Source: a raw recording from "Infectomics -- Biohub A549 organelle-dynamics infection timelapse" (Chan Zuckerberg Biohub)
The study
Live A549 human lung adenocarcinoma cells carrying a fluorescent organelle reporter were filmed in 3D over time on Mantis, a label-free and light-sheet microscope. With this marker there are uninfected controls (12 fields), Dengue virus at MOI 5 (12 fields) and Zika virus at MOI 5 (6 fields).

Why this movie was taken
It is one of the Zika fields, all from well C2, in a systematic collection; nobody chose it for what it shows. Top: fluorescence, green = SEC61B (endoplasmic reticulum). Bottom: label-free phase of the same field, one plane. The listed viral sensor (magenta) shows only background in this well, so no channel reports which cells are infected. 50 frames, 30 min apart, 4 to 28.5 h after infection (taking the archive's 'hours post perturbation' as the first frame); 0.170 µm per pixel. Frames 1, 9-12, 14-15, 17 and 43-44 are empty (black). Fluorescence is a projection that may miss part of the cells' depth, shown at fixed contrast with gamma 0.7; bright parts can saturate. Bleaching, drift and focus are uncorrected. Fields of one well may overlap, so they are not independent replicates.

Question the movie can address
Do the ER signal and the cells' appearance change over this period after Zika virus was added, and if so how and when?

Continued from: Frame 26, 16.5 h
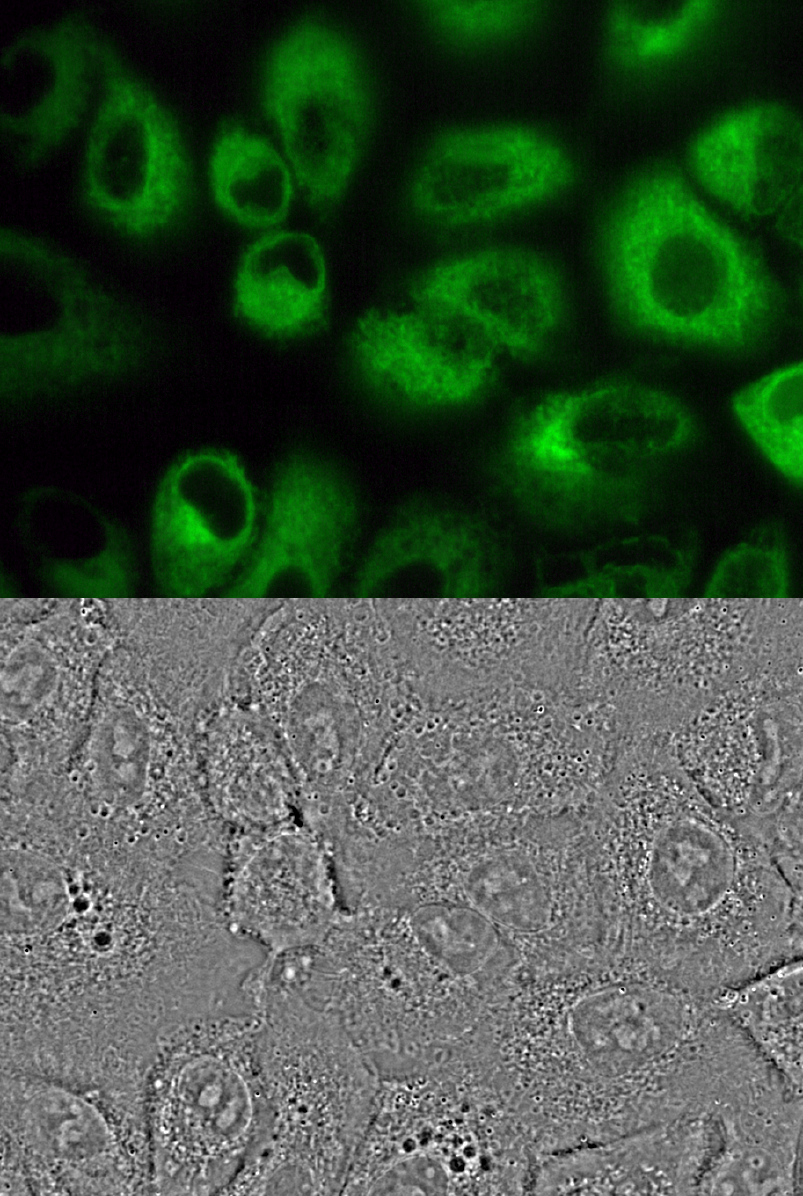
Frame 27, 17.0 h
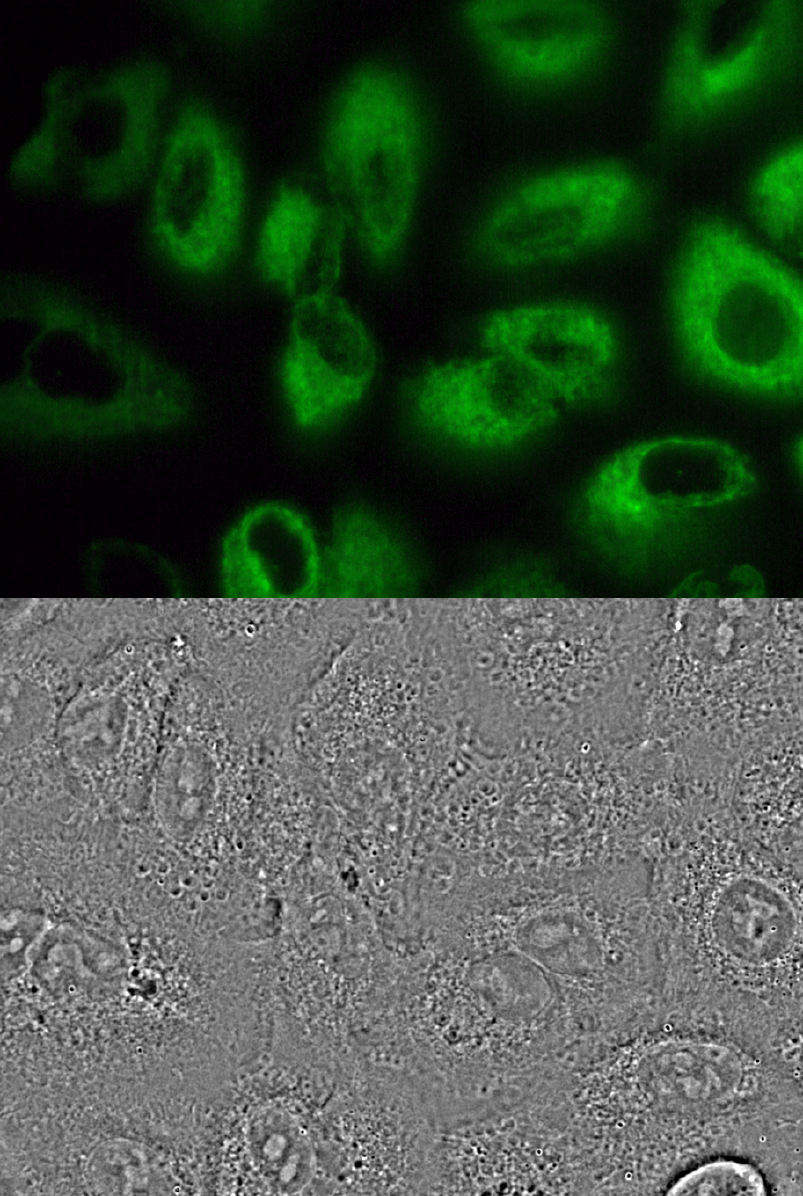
The two daughters are re-spreading into interphase shape. Their bright mitotic edges have gone from phase, both cells have flattened, and the lower one now has a phase-visible nucleus with pale bodies that are probably re-forming nucleoli. SEC61B still lies mostly to one side of each nucleus, but a thin network now crosses the nuclear areas and the deep notches are no longer evident. This supports transient post-mitotic shaping over lasting viral indentation, although the plane has also changed. The whole field shifts about 10 µm together, so this is stage movement and not migration.

The flagged cell keeps its ER beside the nucleus. The patch looks dimmer and broader, while a sharp, continuous SEC61B rim encloses a clear nucleus, so its envelope is evidently intact. Peripheral ER fades in every cell, and uninfected fields dim just as strongly at this time, so a higher focal plane rather than ER loss probably accounts for the weaker patch and for the spindle-shaped cell's smaller lobe. This frame therefore cannot show whether either gathering is growing or dispersing. I see no death.

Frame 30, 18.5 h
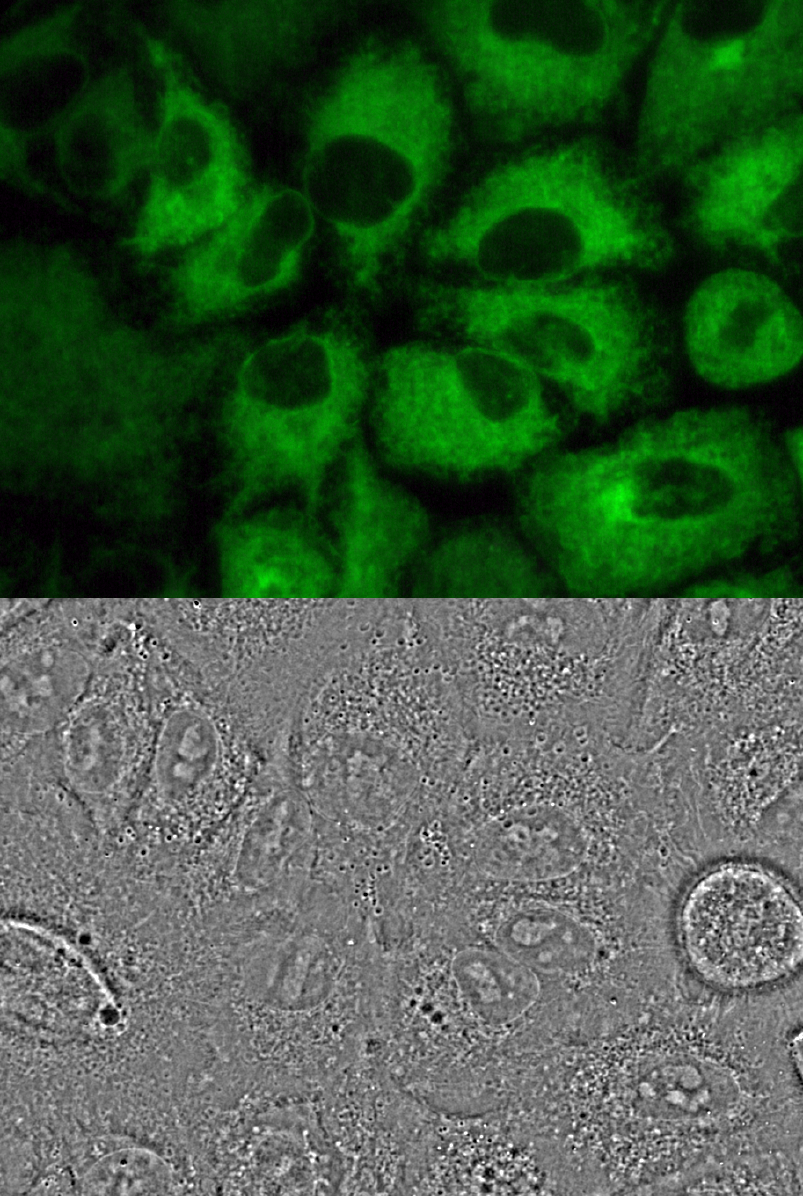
Another cell is probably entering mitosis: the large angular cell at the field edge keeps a broad, clear nucleus through 18.0 h, then within 30 min pulls into a smooth, phase-bright ball. SEC61B fills its cytoplasm around an irregular, rimless central gap, as expected if the nuclear envelope has broken down and ER is excluded from the chromosomes or spindle. Its smooth edge argues against blebbing death, but only division will confirm this.

The earlier daughters complete their return to interphase, with smooth nuclear rims and widening reticular ER.

The flagged cell's juxtanuclear SEC61B patch is bright and compact again from 17.5 h, as focus returns. A persistent local ER gathering is plausible, without identifying Zika.

The dim cell is most likely binucleate or has a deeply lobed nucleus: at 17.0 and 17.5 h a SEC61B strand divides two ER-free hollows, an arrangement already present at 7.5 h. Its nuclear region thickens into a phase-bright dome from 17.5 h, as it also did at 7.0 to 7.5 h, but a thin ER sheet still extends well beyond this dome. The cell has therefore not retracted as a whole, and mitotic rounding is unlikely. The hollows are lost by 18.5 h, probably because the plane now lies below the nuclei.

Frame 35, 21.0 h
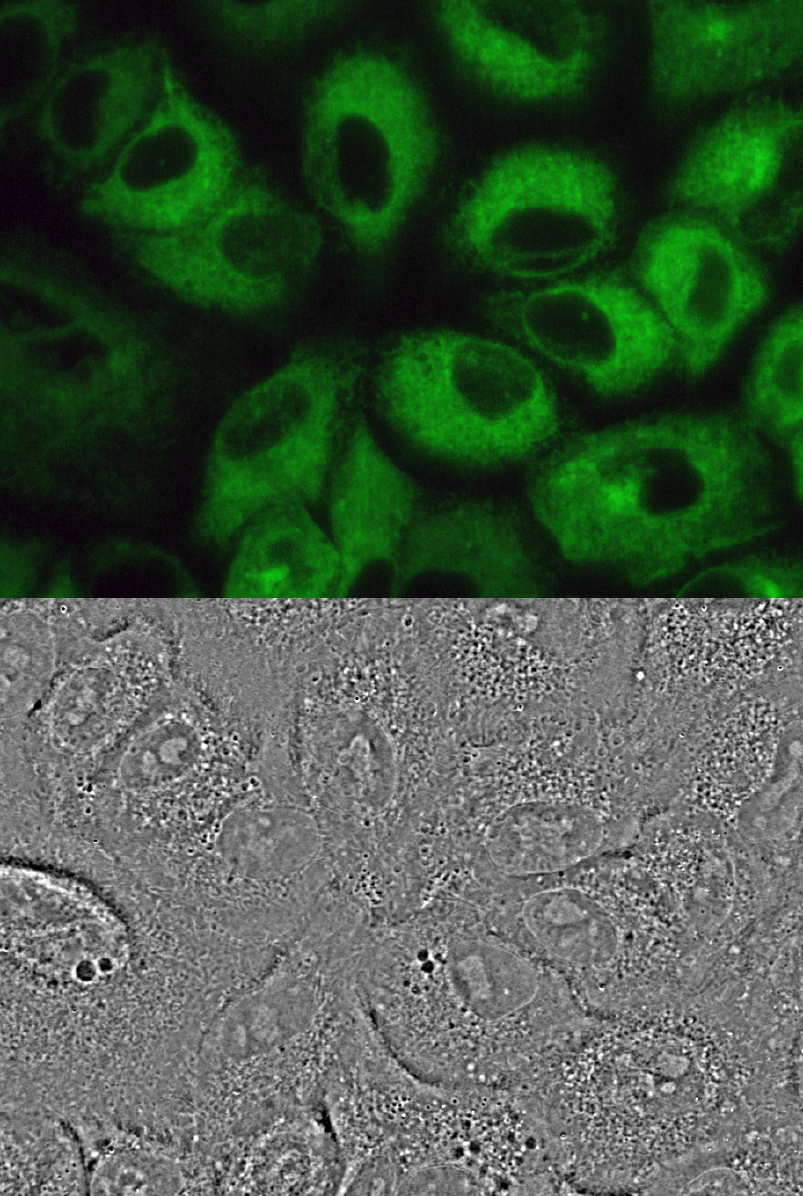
The rounded cell has completed division, confirming mitosis. By 19.0 h it is replaced by two smaller cells, one partly outside the field. The fully visible daughter fills with SEC61B, widens by 19.5 h, and has a nuclear hollow from 20.0 h as ER membrane probably re-encloses the chromosomes. By 21.0 h it lies flat against its neighbour, its ER heaped on one side of the nucleus, as in the earlier daughters. So another cell still divides about 19 h after virus addition, its infection status unknown.

The flagged cell's juxtanuclear SEC61B patch stays bright to 19.5 h, about four times the cell's typical ER signal, then falls to about three times by 21.0 h but persists. The nucleus beside it looks smaller and rounder, possibly because this plane cuts it where the ER indents it. Many cells also lose their lacy ER margins while phase still shows them spread, so a higher focal plane is more likely than shared ER collapse.

The dim, probably binucleate cell keeps its domed, phase-bright nuclear region without dividing. Its phase-dark vacuoles shift within the dome, and the nuclear hollows re-emerge by 21.0 h as the plane rises. It has not burst or blebbed, and nothing here requires damage.

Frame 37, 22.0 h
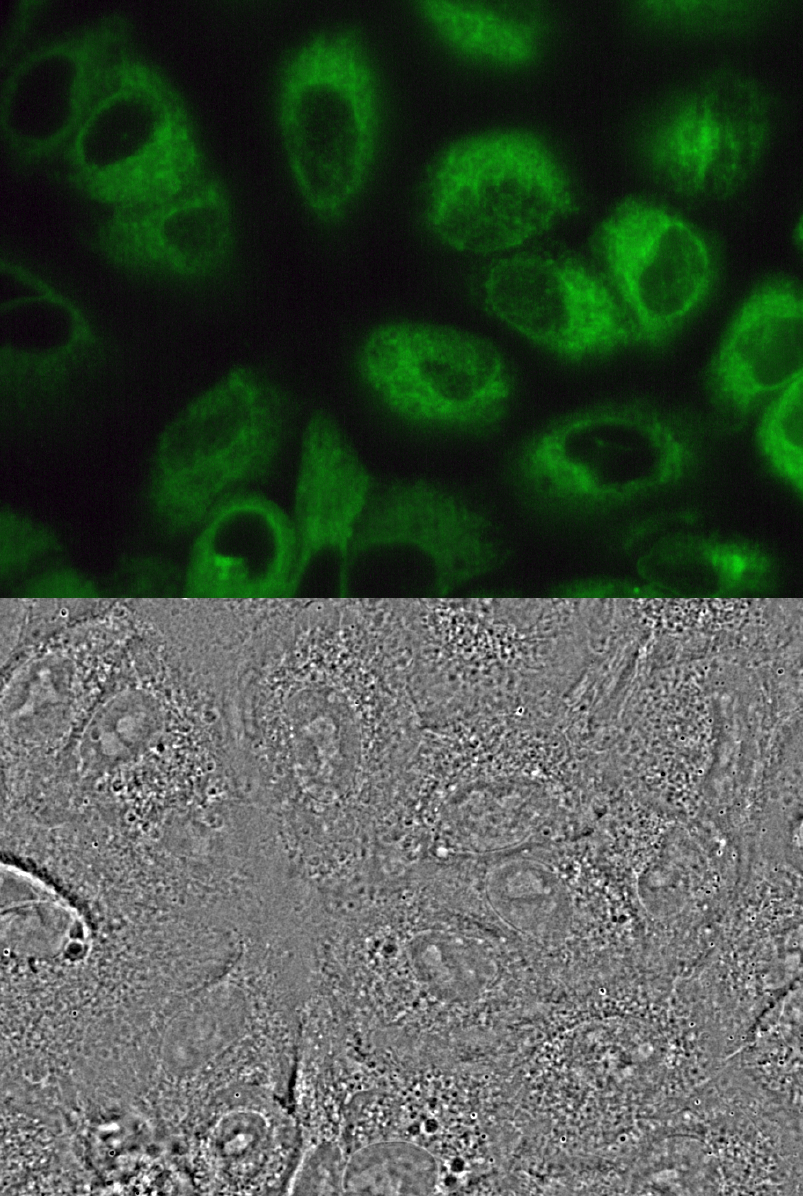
The flagged cell's nucleus is deeply folded where its ER gathers. By 21.5 h its small, round hollow has become a wide oval crossed by a thin SEC61B strand, which fits a nuclear-envelope fold; a similar strand was visible in this nucleus from 6.0 to 10.0 h, so the fold is probably long-lived. The patch thins by 22.0 h, but neighbouring nuclei gain a fine ER veil, phase still shows spread cells, and uninfected fields dim in step, so the focal plane has probably moved toward the cell tops. Whether the patch has changed cannot be told from this frame.

A dim, previously flat cell at the lower field edge turns lumpy and high-contrast in phase from 21.5 h, losing its visible nuclear outline. It could be blebbing and dying or rounding for mitosis; the irregular lumps favour blebbing. Its small neighbour is the spindle-shaped cell, now rounded, and it still holds a compact ER focus pressed into its nucleus, about 9 h after that focus appeared.

The dim binucleate cell's two ER-free hollows are sharp again, divided by the SEC61B strand, as expected when the plane passes through the nuclei. None of these changes identifies infection.

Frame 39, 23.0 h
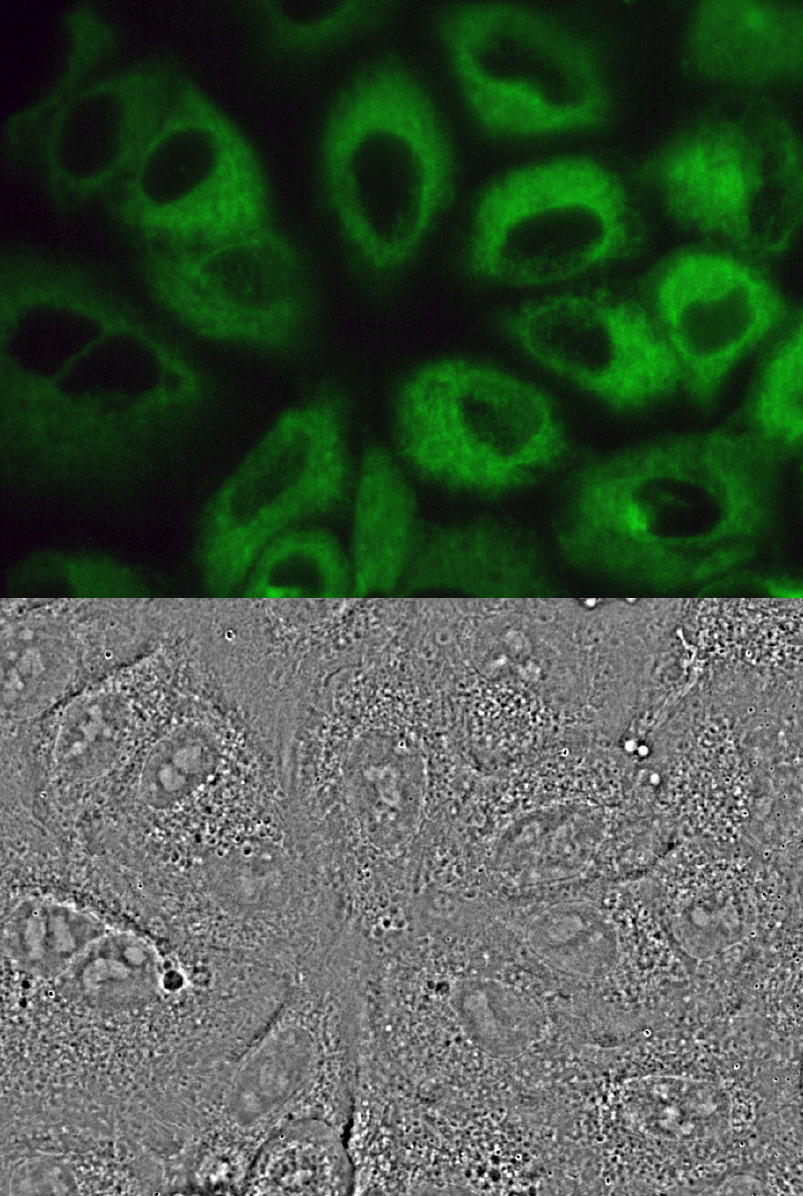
The dim cell's two nuclei are now resolved together as more of it enters the field: each large ER-free hollow coincides in phase with a rounded outline holding pale, nucleolus-like bodies, and a SEC61B strand, probably nuclear envelope, runs between them. It is most likely binucleate, or has one deeply lobed nucleus. Failed cytokinesis could produce this, but its origin was not recorded, and cells with two nuclei also occur in uninfected fields, so it does not point to Zika. The phase-dark body at its tip, sitting in a small ER hole, still looks like a vacuole. The bright edge over its nuclei softens and it lies flatter, without blebbing.

The flagged cell's compact juxtanuclear SEC61B patch is bright again beside a nucleus still crossed by a strand, so its thinning at 22.0 h was probably focus. Several nuclei lose their ER veil together, consistent with a lower focal plane.

The lumpy cell breaks into bright, irregular bodies in phase by 22.5 h, which makes dying more likely than mitosis, but it is leaving the field and its fate is unresolved.

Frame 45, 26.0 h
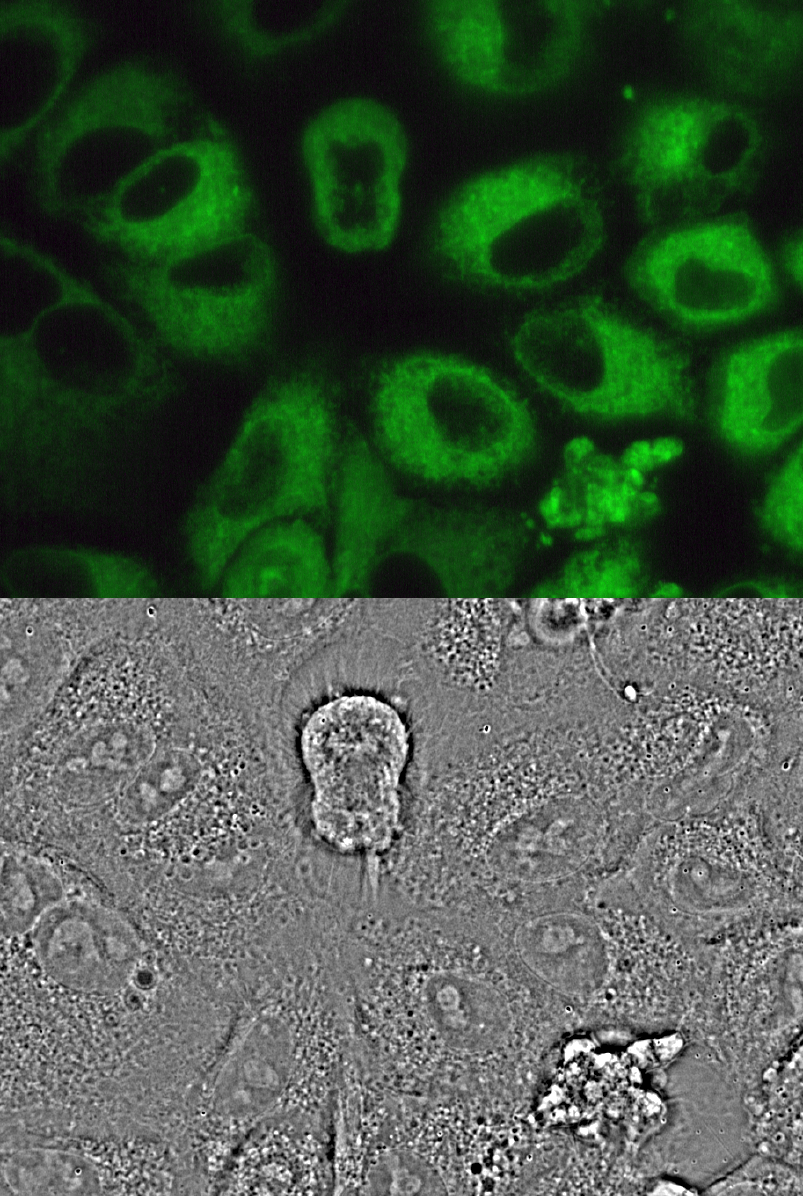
The flagged cell has died, the first death I can follow clearly here. At 23.5 h it was still flat with an intact nuclear hollow. By 24.0 h it had broken into a cluster of rounded, SEC61B-containing bodies beside bare substrate it had covered, and by 26.0 h the remnants are a tighter, brighter clump. This speed and fragmentation fit apoptotic blebbing, in which actomyosin contraction divides the cell and its ER into membrane-bound bodies, though no death marker confirms it. Its juxtanuclear ER gathering was already dense at 5.5 h, about 18 h before it broke up, and the spindle-shaped cell keeps a similar focus without dying. Zika-induced stress remains possible, but the gathering did not clearly announce death, and one unidentified cell cannot separate infection from sporadic death.

A second high-contrast clump trailing fibres straddles the upper edge at 26.0 h; it may be another dying cell or one rounded for division. The neighbours in view keep smooth nuclei and reticular ER, so damage is not field-wide. Another tall cell, flat until 24.5 h, is now dividing: it is rounded on retraction fibres and waisted, probably by an ingressing cytokinetic furrow, with ER crowded around a dumbbell-shaped central space. Division and death therefore coexist at 26 h.

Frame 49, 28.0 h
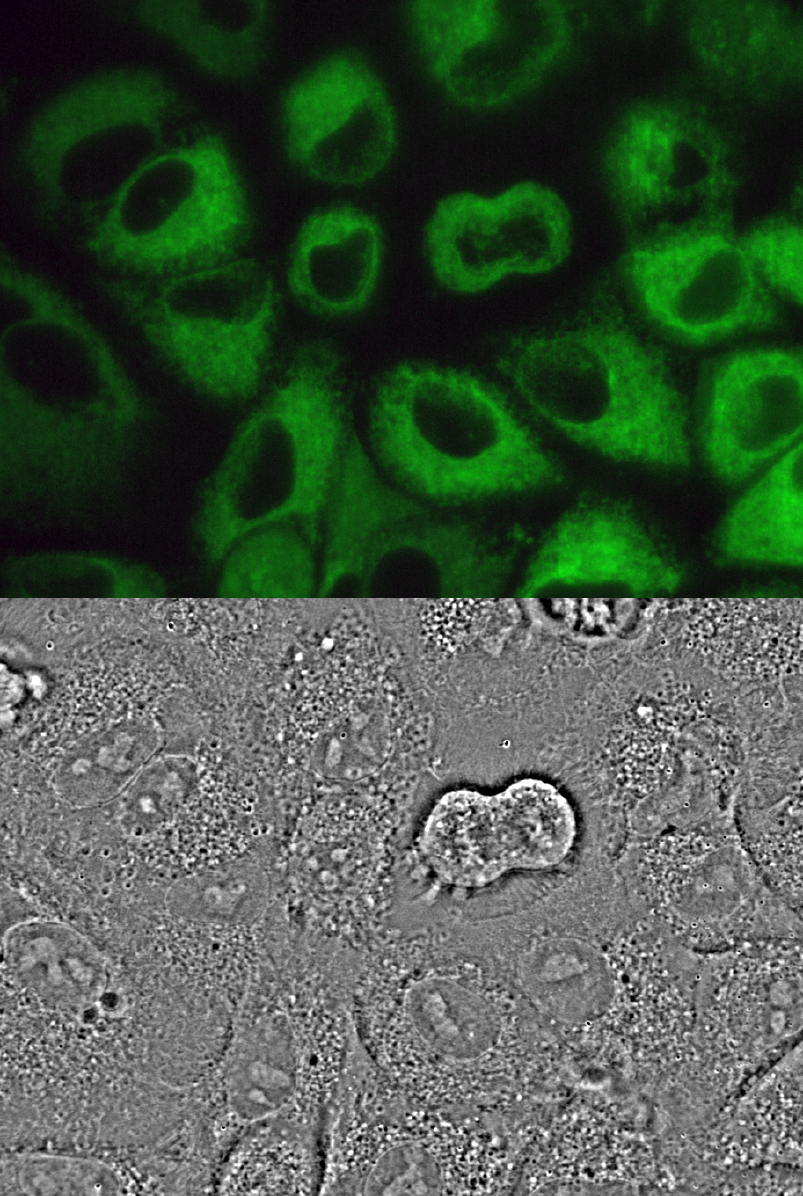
The tall cell completes division, and a neighbour enters mitosis. By 26.5 h the tall cell's two daughters already have ER-free nuclear hollows edged by SEC61B, so their envelopes are probably re-forming. Over the next 1.5 h they flatten and phase-visible, probably nucleolar, bodies return.

The large cell beside them still has a smooth nucleus at 27.0 h. By 27.5 h it contracts and SEC61B strands divide its nuclear area, consistent with envelope breakdown and ER entering around chromosomes. By 28.0 h it is rounded and waisted, with ER around a dumbbell-shaped space, so it has probably passed anaphase and begun furrowing. Progress this fast argues against prolonged spindle-checkpoint arrest, whatever its infection status.

The dead cell's remnants dim and tighten by 26.5 h and are mostly gone by 27.0 h, probably detached; engulfment is not seen. Neighbours spread into the vacated substrate, keeping reticular ER and intact nuclei. The clump at the upper edge stays lumpy and bright in phase from 26.0 to 28.0 h, longer than the dividing cells here stay rounded, so it is more likely a dying or detached cell than a mitotic one. I see no shared ER remodelling, and no death spreading through the cells in view.

